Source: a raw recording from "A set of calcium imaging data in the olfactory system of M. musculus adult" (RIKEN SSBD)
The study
The authors use two-photon GCaMP imaging in living adult mice to compare activity during nasal airflow and during odors at several dilutions, in sensory neurons, their axon terminals in glomeruli, and mitral/tufted cells.

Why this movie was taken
It is one of many recordings in that comparison, not chosen for its content. A tracheotomized mouse expresses GCaMP3 (brighter when calcium rises) in olfactory bulb mitral/tufted cells; that these are dendrites in glomeruli is inferred. Artificial sniffing runs at one cycle per 0.6 s (inferred). Benzaldehyde 1:100 (inferred from the label) is given for 12 s; onset, about 55 s, is inferred from other trials, not recorded. Both panels show the same 465 x 24 µm strip, 0.66 µm per pixel, enlarged 3x. Top: fluorescence, gray. Bottom: dF/F against the 48-53 s mean, blurred 4 µm: black no change, red +30%, yellow +80%, white +150% or more, blue -25%, cyan -50%. There are 259 frames, 0.108 s apart, each averaging 3 scans, from 48.0 to 75.9 s of an 81 s recording. No motion or bleaching correction; detector offset not subtracted.

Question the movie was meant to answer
Does calcium signal in the strip change around the odor exposure or with the sniff cycle, and if so where, when and in which direction?

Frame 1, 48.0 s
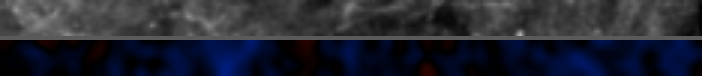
Mitral and tufted cells, the olfactory bulb's output neurons, carry the GCaMP3 here, and the strip probably crosses their apical dendritic tufts inside glomeruli. The resting sensor shows a felt of fine neuropil with a few brighter thin processes, probably dendrites. The dark gaps between them are probably vessels or unlabelled periglomerular cells.

From other work, each glomerulus collects axons of sensory neurons sharing one odorant receptor. Their glutamate depolarizes the tufts, and calcium enters through NMDA receptors and voltage-gated channels, while periglomerular and granule cells provide inhibition. Some sensory neurons also respond to airflow itself, so sniffing alone can drive the bulb rhythmically. Tracheotomy separates breathing from nasal flow, letting the pump set the sniff. Benzaldehyde will test whether odor adds to, replaces or suppresses that airflow-driven activity, and in which glomeruli.

For now the tufts are in their pre-odor state, presumably receiving air alone. Most of the strip sits slightly below its own baseline mean, with only small, scattered patches slightly above, and no glomerulus-sized domain is strongly active. The shallow dip could be a low point between sniff-driven calcium rises, but detector noise or a slight focus shift would look the same in one frame; following frames must show whether it recurs every 0.6 s.

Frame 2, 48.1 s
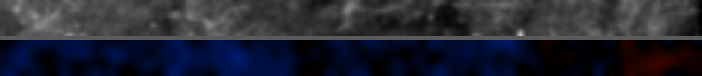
The tufts at one end of the strip have moved together from slightly below their baseline mean to slightly above it, while those along most of the rest remain a little below. The weak rise spans about 50 µm, roughly the width of a mouse glomerulus. That is the scale expected if the tufts of sister mitral and tufted cells, sharing one glomerulus's sensory input, were depolarized together, perhaps by airflow acting on receptor neurons, since odor is not expected yet.

The different behavior of neighboring stretches argues against a uniform brightness fluctuation across the whole strip. However, the change is small and lasts only one frame so far, so noise or a local tissue shift, as from pulsing vessels, could produce it. GCaMP3 should blur a burst of activity over several frames, so a real rise should persist briefly, and a sniff-driven one should return about every 0.6 s, or between five and six frames.

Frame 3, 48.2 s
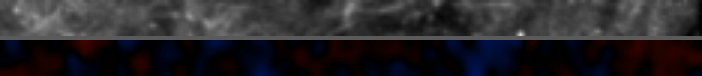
The tufts along most of the strip have come back to about their baseline mean, so the broad shallow dip of the first two frames has largely ended within about 0.1 s. What remains is a fine mosaic of small patches slightly above and below baseline, too small and scattered to be glomerular responses. The end stretch stays weakly raised for a second frame, which slightly favors a real calcium rise in one glomerulus's tufts over single-frame noise. A stretch of roughly 40 µm beside the dark gap in mid-strip still lags below baseline.

If sniffing is responsible, airflow-driven receptor input may be lifting calcium across many glomeruli, with the end stretch having risen first. Yet the changes are barely above frame-to-frame flicker, and a small focus shift could also lift a wide area together. Only a return of the same dip and order near 0.6 s would support the sniff reading.

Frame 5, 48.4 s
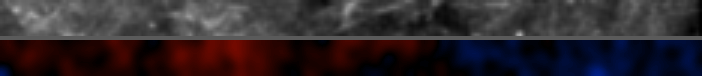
The tufts now divide into two groups at the dark gap past mid-strip. Over about 290 µm on one side they rise together above baseline within 0.1 s, then strengthen in a central stretch of roughly 70 µm to perhaps +10 to 15%. The tufts beyond the gap fall slightly below baseline. The rise has lasted two frames and its peak is about as wide as a glomerulus, so airflow-driven receptor input could be depolarizing these dendrites, while neighbors with weaker input, or receiving inhibition through periglomerular or granule cells, stay low.

The end stretch rose first and has already dropped below baseline, so its swing runs about 0.2 s ahead of the rest. That order would suit glomeruli excited at different phases of one sniff. A slight tilt or focus shift of the tissue could also give near-simultaneous opposite changes; sideways displacement stays under about 0.6 µm and does not follow the swing. A repeat near 48.9 to 49.0 s would favor sniffing, unless the pump also moves the tissue.

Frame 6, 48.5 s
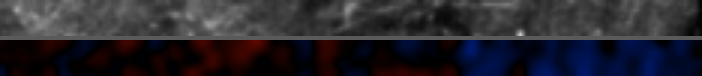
The tufts on the side that had risen mostly fall back toward baseline within 0.1 s, leaving scattered patches and a weaker remnant in the central stretch that peaked. Counting the first dip, they have now gone through most of one swing of about ±5 to 10%, with a length that would suit a single 0.6 s sniff. The fall, from about +10% to +4% at the center, is quick but not beyond the sensor: GCaMP3 loses half its signal in roughly 0.13 s as purified protein at body temperature, and decays over about 0.2 s in heart cells [PMC4630588]. Airflow-driven depolarization that ebbs as the sniff ends therefore remains possible.

The tufts beyond the dark gap stay slightly below baseline for a third frame, as if at the opposite phase of the same swing; calcium ebbing between sniffs or local inhibition could keep them low. Sideways displacement is too small and follows a different course, but a focus shift could still contribute. A single swing cannot settle it, and no glomerulus yet shows a lasting response.

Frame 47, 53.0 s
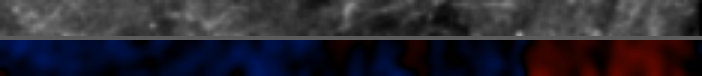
The tufts are swinging with the sniff before any odor is due: over the past 5 s their calcium signal has risen and fallen by about ±3 to 5% every 0.60 s along almost the whole strip. No glomerulus has gained a lasting rise or fall. The tufts in the last 110 µm or so now stand up to about 10% above baseline while most on the other side are slightly below. The two sides repeat this exchange cycle after cycle, the end tufts peaking about 0.2 s before the opposite end.

The timing changes abruptly about 350 µm along the strip, roughly 50 µm beyond the gap, which suits a border between glomeruli whose receptors answer airflow at different phases. In other work, mitral and tufted cells also lock to the sniff without odor, with type-specific timing [PMC7378796]. Sideways tissue movement is only about 0.2 µm and lacks this rhythm, so it is not the cause; pump-driven focus movement remains possible. The narrow stretch just beyond the gap also swings, but drifts slowly below baseline. Odor must exceed these swings and persist to count as a response.

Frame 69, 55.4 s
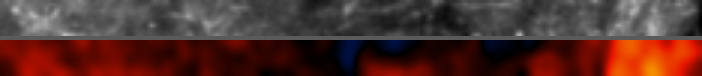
The tufts at the end of the strip beyond the dark gap now show the first convincing activation, climbing from near baseline to about +40 to 60% within 0.1 s. The active stretch is at least 60 µm long, runs off the strip and has a sharp inner edge, as expected if sister mitral and tufted dendrites share one glomerulus's input. Its fine processes brighten in place, so calcium entry explains this better than movement.

Coming just after the inferred onset at 55 s, this is probably benzaldehyde reaching the nose on an inhalation and driving receptor-neuron glutamate release. The same tufts were mildly raised one sniff cycle earlier, to a little over +10%, then sank over about 0.3 s. The new surge starts about 0.65 s after that rise, at the usual moment in their rhythm, so odor seems to ride on the existing sniff-paced input.

Tufts at the opposite end rise by about 15 to 20% in the same frame, more than in any earlier swing, and a spot beside the gap starts to brighten too, so a wider response may be beginning. Persistence or return with the next sniff will be the test.

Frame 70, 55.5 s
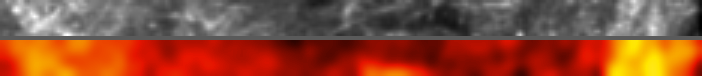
The odor-time activation is now recruiting tufts along nearly the whole strip, with glomerulus-sized peaks on a weaker general rise. The end tufts beyond the dark gap climb further, to about +80%, so they pass the first persistence test. The opposite end, over roughly 80 µm, jumps from about +20% to +50 to 60%. A third patch, about 50 µm wide beside the gap, reaches a similar level at its brightest.

Benzaldehyde at 1:100 is strong enough to drive many receptor types, probably including low-affinity ones. The one-frame lead of the first end could reflect stronger receptor drive reaching threshold sooner in the same inhalation, but these tufts already led each sniff before odor, so their timing may simply be earlier. Processes brighten in place and no stretch remains below baseline, which argues against movement as the main cause. The +15 to 30% between peaks could be weaker glomeruli or out-of-focus dendrites. Inhibition, if recruited, is not yet lowering any tuft's calcium below baseline.

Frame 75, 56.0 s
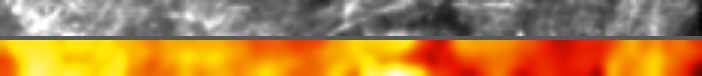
The benzaldehyde response is building over one sniff cycle, and its glomeruli differ in timing. The tufts at the end beyond the dark gap peak first, near +80%, then sag to about +50% over 0.3 s. The opposite end peaks around 55.6 s, and the stretch next to it 0.1 to 0.2 s later. The patch beside the gap climbs past +100% and barely declines.

Then, about 0.6 s after the first surge, nearly the whole strip rises within 0.1 s, including the weak stretch beyond the gap. That probably marks the next odor-laden inhalation, though some shared movement or out-of-focus signal may add to it. Because GCaMP3 has not recovered between sniffs, signals can sum. The end that led has so far climbed back to about +65%, and one frame into the surge its peak cannot be judged.

The earliest tufts are now overtaken, so my idea that stronger drive explains their lead is weakened; receptor kinetics or tufted-versus-mitral timing could contribute.

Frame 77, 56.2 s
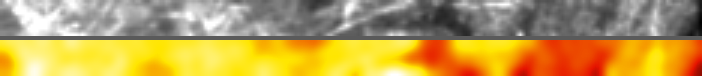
Benzaldehyde's second surge is carrying the tufts above their first-cycle levels, and the glomeruli again peak at different times. Over the roughly 300 µm on the far side of the dark gap, most of the increase comes in the first 0.1 s, then slows. The opposite end passes +100%, and a patch about 50 µm wide nearer mid-strip climbs from about +65% to +95%. Its fine processes brighten in place, so calcium entry fits better than movement, probably as new receptor input adds to calcium and GCaMP3 signal left from the previous sniff.

The end tufts beyond the gap again turn over first, peaking near +80% and then easing while others hold or rise. This repeated order favors glomerulus-specific timing, perhaps from receptor kinetics or early periglomerular inhibition. These tufts fully regain their first peak, so adaptation is not yet evident there.

A stretch of about 60 µm beside them stays near +40%, probably weakly driven dendrites or out-of-focus signal.

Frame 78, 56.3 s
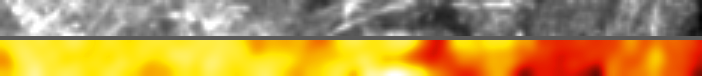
The benzaldehyde response is ebbing at both ends of the strip while the tufts between them hold. The end tufts that lead each cycle drop to roughly +50 to 60% within 0.1 s, and their processes dim in place, which argues against sideways movement, though not against a small focus shift. The opposite end loses about as many points, from near +120% to +100% at its brightest. Receptor input to these glomeruli is probably ebbing between inhalations, letting calcium be cleared. Periglomerular inhibition could hasten that, but the drop is not clearly faster than GCaMP3 decay allows.

The weaker stretch beside the leading end slips together with it, from about +40% to +30%, so it may share its sniff timing or contain some of its out-of-focus signal. Between about 100 µm in from the opposite end and the gap, tufts stay near +70 to 100%, and the patch beside the gap stays brightest. These tufts probably receive longer-lasting input. A new rise near 56.6 s would extend the sniff-paced pattern.

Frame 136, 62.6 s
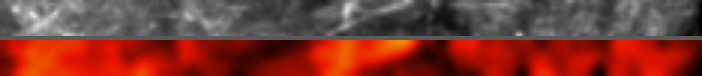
The tufts are still answering each sniff about 7 s into the inferred odor period, but most of the sustained calcium elevation has gone. Over the last cycle, the end tufts beyond the dark gap fall from about +30% to near +5% within 0.4 s, then jump back to +25 to 30% in a single frame. The opposite end peaks slightly later, near +50 to 60%, and retains about +20% at its low point. The end beyond the gap therefore still leads, supporting glomerulus-specific timing, although pump-linked movement may sharpen the swings.

If odor is still flowing, adaptation, which I had called less supported, is now likely: receptor neurons may desensitize, while presynaptic and periglomerular inhibition limit their drive. A falling odor concentration could also contribute, and bleaching alone cannot explain such uneven loss. Beside the gap, the brightest spot has nearly collapsed while neighboring oblique processes hold +40 to 50%, so that patch probably contains dendrites with different inputs or calcium clearance.

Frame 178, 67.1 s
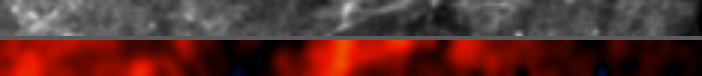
The tufts are still answering each sniff about 12 s after the inferred odor onset, now on an uneven, lower floor. At the end beyond the dark gap, the elevation between sniffs is gone: calcium signal peaks near +20%, then returns to baseline or just below. The opposite end still reaches about +50%, with a floor near +10 to 15%, and processes beside the gap stay above about +25%. These probably belong to glomeruli with stronger or slower-ending receptor input, while adaptation and inhibition have nearly silenced the first between inhalations.

The end beyond the gap still turns first, but its lead over the opposite end has shrunk to about 0.05 s, against 0.2 s before odor, so strong receptor drive may be pulling the glomeruli toward a common phase. The weak stretch beside it moves in step with it and stays slightly weaker, so shared timing or out-of-focus signal both remain possible. The separate stretch just beyond the gap reaches about +30% and is now the stronger.

The falls of about half in 0.1 s are near the limit of GCaMP3 kinetics, leaving some room for movement. Because the inferred offset is only now due, none of this loss can be assigned to odor removal.

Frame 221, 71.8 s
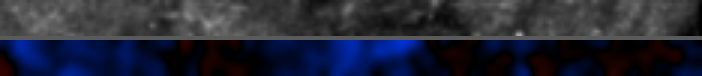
The tufts have lost their benzaldehyde response, and those that responded most now sit below their pre-odor level. The sustained signal collapsed right at the inferred offset: the opposite end fell from about +40% at 67.0 s to below baseline by 67.7 s, without its next sniff pulse. The tufts beyond the gap instead kept pulsing to about +15 to 20% for another second and faded by about 69.5 s, and a central stretch gave two pulses of about +10 to 15%. Lingering odor, or airflow drive returning at once, could explain these.

Through the present sniff cycle the oblique processes beside the gap are still up to 15 to 20% below baseline, as is much of the opposite end by about 10%. The deficit is deepest where the odor response was strongest, so this is probably post-odor suppression: adapted receptor neurons, lingering inhibition or calcium-activated potassium currents could each cut resting activity. Bleaching alone would not spare the tufts beyond the gap, though some focus drift could contribute.

Those spared tufts still swing every 0.6 s by about ±4%, as before odor, while the swing of the oblique processes has shrunk to about ±1%, a third of its pre-odor size. Simple pump-linked movement should not shrink so selectively, so airflow-driven input is the likelier source.

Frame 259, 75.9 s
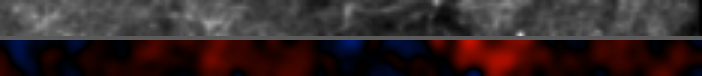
The tufts have largely recovered from post-odor suppression, while sniff-paced swings continue. Through the last cycle, the oblique processes beside the gap stay between baseline and about -10%, shallower than the earlier -15 to -20%. Only part of the opposite end remains clearly low, near -10%. This recovery rules out bleaching as the main cause of the dip and fits slow relief from adaptation, inhibition or potassium currents, though focus drift could contribute.

Tufts mid-strip and just beyond the gap start the cycle near +15% at their brightest, sink to baseline or below within 0.2 s, then rise again about 0.5 s after the start. The stretch just beyond the gap, weak at the first odor inhalation, now peaks highest, near +20 to 25%, perhaps because airflow favors different glomeruli than benzaldehyde. In this last cycle the whole strip slides about 2 µm and starts back, the largest displacement of the recording, so movement may add to these final values. Over the whole post-odor period, however, sideways displacement has no 0.6 s rhythm, so it does not explain the regular swings, still less the sustained odor-time rise.

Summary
Mitral and tufted cells receive glutamate from receptor axons in glomeruli; GCaMP3 reports the resulting calcium entry into what are probably their dendritic tufts. From 48 to about 55 s, the tufts swung by only ±3 to 5% every 0.60 s, with no lasting response; the end beyond the dark gap led the opposite end by about 0.2 s. At about 55.4 s, benzaldehyde probably reached the nose: those end tufts rose first, then nearly the whole strip within 0.1 s. A second surge about 0.6 s later lifted several glomerulus-sized patches to about +80 to 100% or more.

The elevation then declined unevenly, probably through receptor adaptation and inhibition. At the kymograph site, about 95 µm in from the opposite end, the signal peaked around 56 to 57 s, then fell, with pulses about 0.6 s apart until about 67.5 s. Most of the response collapsed within about 1 s, consistent with odor removal, while tufts beyond the gap kept pulsing above baseline for another one to two seconds. The opposite end was below baseline by 67.7 s, the processes beside the gap soon after; both stayed low for about 7 s and had largely recovered by 75.9 s.

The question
Clearly for both parts. The tufts' calcium signal rises around the odor exposure, along nearly the whole strip but unequally (55.4 to 56.3 s), stays partly elevated (62.6, 67.1 s), and falls below baseline in selected tufts afterward (71.8 s). Onset and offset match the inferred 12 s exposure, and three sister trials of the same strip repeat the pattern, starting between 55.2 and 55.6 s. Odor timing was not recorded, and without a blank a valve artifact cannot be excluded.

The signal also follows the sniff cycle throughout, before, during and after odor. Peak swings during odor are about ±9 to 15% in most stretches, against ±3 to 5% before it. The end beyond the gap leads the opposite end by about 0.2 s before odor, 0.05 to 0.1 s during it and 0.1 s after it, with a sharp change of timing about 350 µm along the strip. All four trials show this. Sideways tissue movement lacks the rhythm; pump-driven focus movement is not measured, but the selective loss of the rhythm in some tufts after odor makes it an unlikely main cause.

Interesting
1. The sustained elevation fades much faster than the sniff pulses. At the opposite end the mean falls from about +80% at 57 s to +25% near 67 s, while the pulses shrink only from about ±17% to ±12%. Adaptation may remove the tonic part first, or early receptor input may outlast each inhalation. The pattern is fairly certain, its cause is not. Lower concentrations, a faster sensor and imaging of receptor axons would separate these.

2. Tufts that responded most strongly are later suppressed for several seconds and lose most of their sniff-paced swing, while the end beyond the gap keeps both its level and its swing. Recovery argues against bleaching; adapted receptors, lingering inhibition or potassium currents could act. Fairly sure, since sister trials agree on the strongly driven processes beside the gap. Repeat trials with a calcium-independent reference label, receptor-axon imaging and local GABA-receptor block would test it.

3. Neighboring tufts follow different courses. The end beyond the gap surges first and loses its floor early, and the weak stretch beside it keeps the same timing. The stretch just beyond the gap is weak at the first odor inhalation, then by the second and third stands level with or above that end, with the later timing of the far side. Different receptors or mitral-versus-tufted identity could explain this; in other work, tufted and mitral cells lock to the sniff at different phases even without odor [PMC7378796]. The difference is clear, glomerular identity a guess. Mapping glomerular borders, varying dilution and labeling each cell type would help.

